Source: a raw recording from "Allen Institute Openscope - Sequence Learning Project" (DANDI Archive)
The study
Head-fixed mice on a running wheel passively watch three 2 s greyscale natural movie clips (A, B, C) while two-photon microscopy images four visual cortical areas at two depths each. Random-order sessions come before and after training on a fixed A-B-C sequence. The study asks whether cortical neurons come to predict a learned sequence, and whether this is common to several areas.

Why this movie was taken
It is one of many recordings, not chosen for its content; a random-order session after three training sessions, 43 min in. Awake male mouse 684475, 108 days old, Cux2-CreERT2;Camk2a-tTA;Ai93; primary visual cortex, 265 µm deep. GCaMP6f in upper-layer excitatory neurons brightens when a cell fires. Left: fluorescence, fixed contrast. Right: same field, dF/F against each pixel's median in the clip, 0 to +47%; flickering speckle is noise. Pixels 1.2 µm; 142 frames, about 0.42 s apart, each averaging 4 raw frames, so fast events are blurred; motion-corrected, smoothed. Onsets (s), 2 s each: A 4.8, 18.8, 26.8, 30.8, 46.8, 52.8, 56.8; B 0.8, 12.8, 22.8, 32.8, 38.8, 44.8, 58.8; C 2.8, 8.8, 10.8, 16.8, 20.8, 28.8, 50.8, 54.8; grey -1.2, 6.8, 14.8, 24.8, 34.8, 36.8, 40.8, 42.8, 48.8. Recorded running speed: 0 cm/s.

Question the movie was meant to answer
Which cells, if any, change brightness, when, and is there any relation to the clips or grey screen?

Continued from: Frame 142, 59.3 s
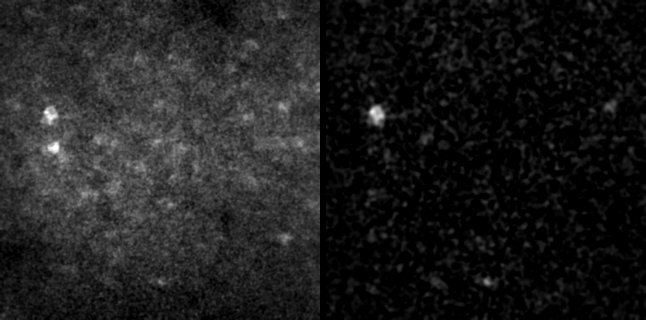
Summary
Upper-layer excitatory neurons in mouse visual cortex combine feedforward visual drive with recurrent and feedback input. Calcium entering as they spike brightens GCaMP6f, which fades after firing slows. Here a mostly quiet population fired in brief bursts, a few cells at a time, with changing membership, over a faint diffuse signal, probably neuropil, that followed the clips more regularly.

The clearest shared events were a group rising within about 0.7 s of the first A (5.0–5.5 s), another around C's onset after grey (9.2 s), and late-B groups (14.3 and 24.4 s). The diffuse signal rose by about 2% at 0.8–1.6 s into all six full Bs and fell as each ended; on average it was highest early in A and lowest under grey.

Strong bursts also occurred under grey (8.8, 15.1–16.0, 26.5, 35.3–36.1, 42.0 s), yet the population was almost silent around 37.4 s. One lower-left neuron burst repeatedly under clips and grey until about 30 s, then stayed silent. Visual images drove part of the firing; spontaneous activity, internal state or responses to losing the movie could explain the rest.

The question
Yes, in part. Many cells change brightness, and there is a relation to the clips beyond chance: shuffling the clip labels did not reproduce the field-wide pattern, and 14 of 88 active sites were tuned at p < 0.01 where about one is expected. B gives the most regular response. The bright left cell's neighbour fired late in five of six Bs and a bottom-left cell in three (14.3, 24.4, 40.3 s). Around C's onset an upper cell and a lower-right cell each fired in five of eight presentations, mostly in the first half; the upper cell also fired early in some As and late in two Bs, so it is not C-selective. The first A's onset group did not return. None of these cells fired on every trial, and several also fired under other clips or grey, so single-trial responses remain unreliable. Grey neither reliably drives nor silences cells. Prediction cannot be tested with so few repeats.

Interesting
1. The diffuse signal follows the clips more faithfully than most cells. Its time course across A, B, C and grey was similar in two other V1 recordings of this mouse (correlations 0.91 and 0.79), including one from an earlier session, so it probably reflects clip content. In other work, neuropil responses to gratings were more reliable than those of neighbouring cells (PMC5519560). It scales with tissue brightness, which argues against screen light leaking in. Confidence is high that it is clip-locked, lower for its source; imaging labelled input axons would help.

2. The full late-B group appeared only in the two C-to-B trials, although the neighbour and the diffuse rise also followed A or grey. Preceding content might change excitability, adaptation or expectation. Confidence is low: two trials, both in the more active first half. Comparing many Bs by predecessor, before and after training, with pupil size as a covariate, would test it.

3. Activity fell after about 30 s, from 2.9 to 1.5 active sites per frame, and the C-onset cells failed in the last two Cs although the mouse never ran. A drift in arousal or adaptation could explain this; pupil recording would separate them.

4. One left cell stays bright throughout, yet still produces transients, so it retains calcium dynamics. It may express more GCaMP6f or have high resting calcium or tonic firing. Confidence is high for the brightness and low for the cause. Z-stacks checking nuclear filling and targeted electrophysiology would help.

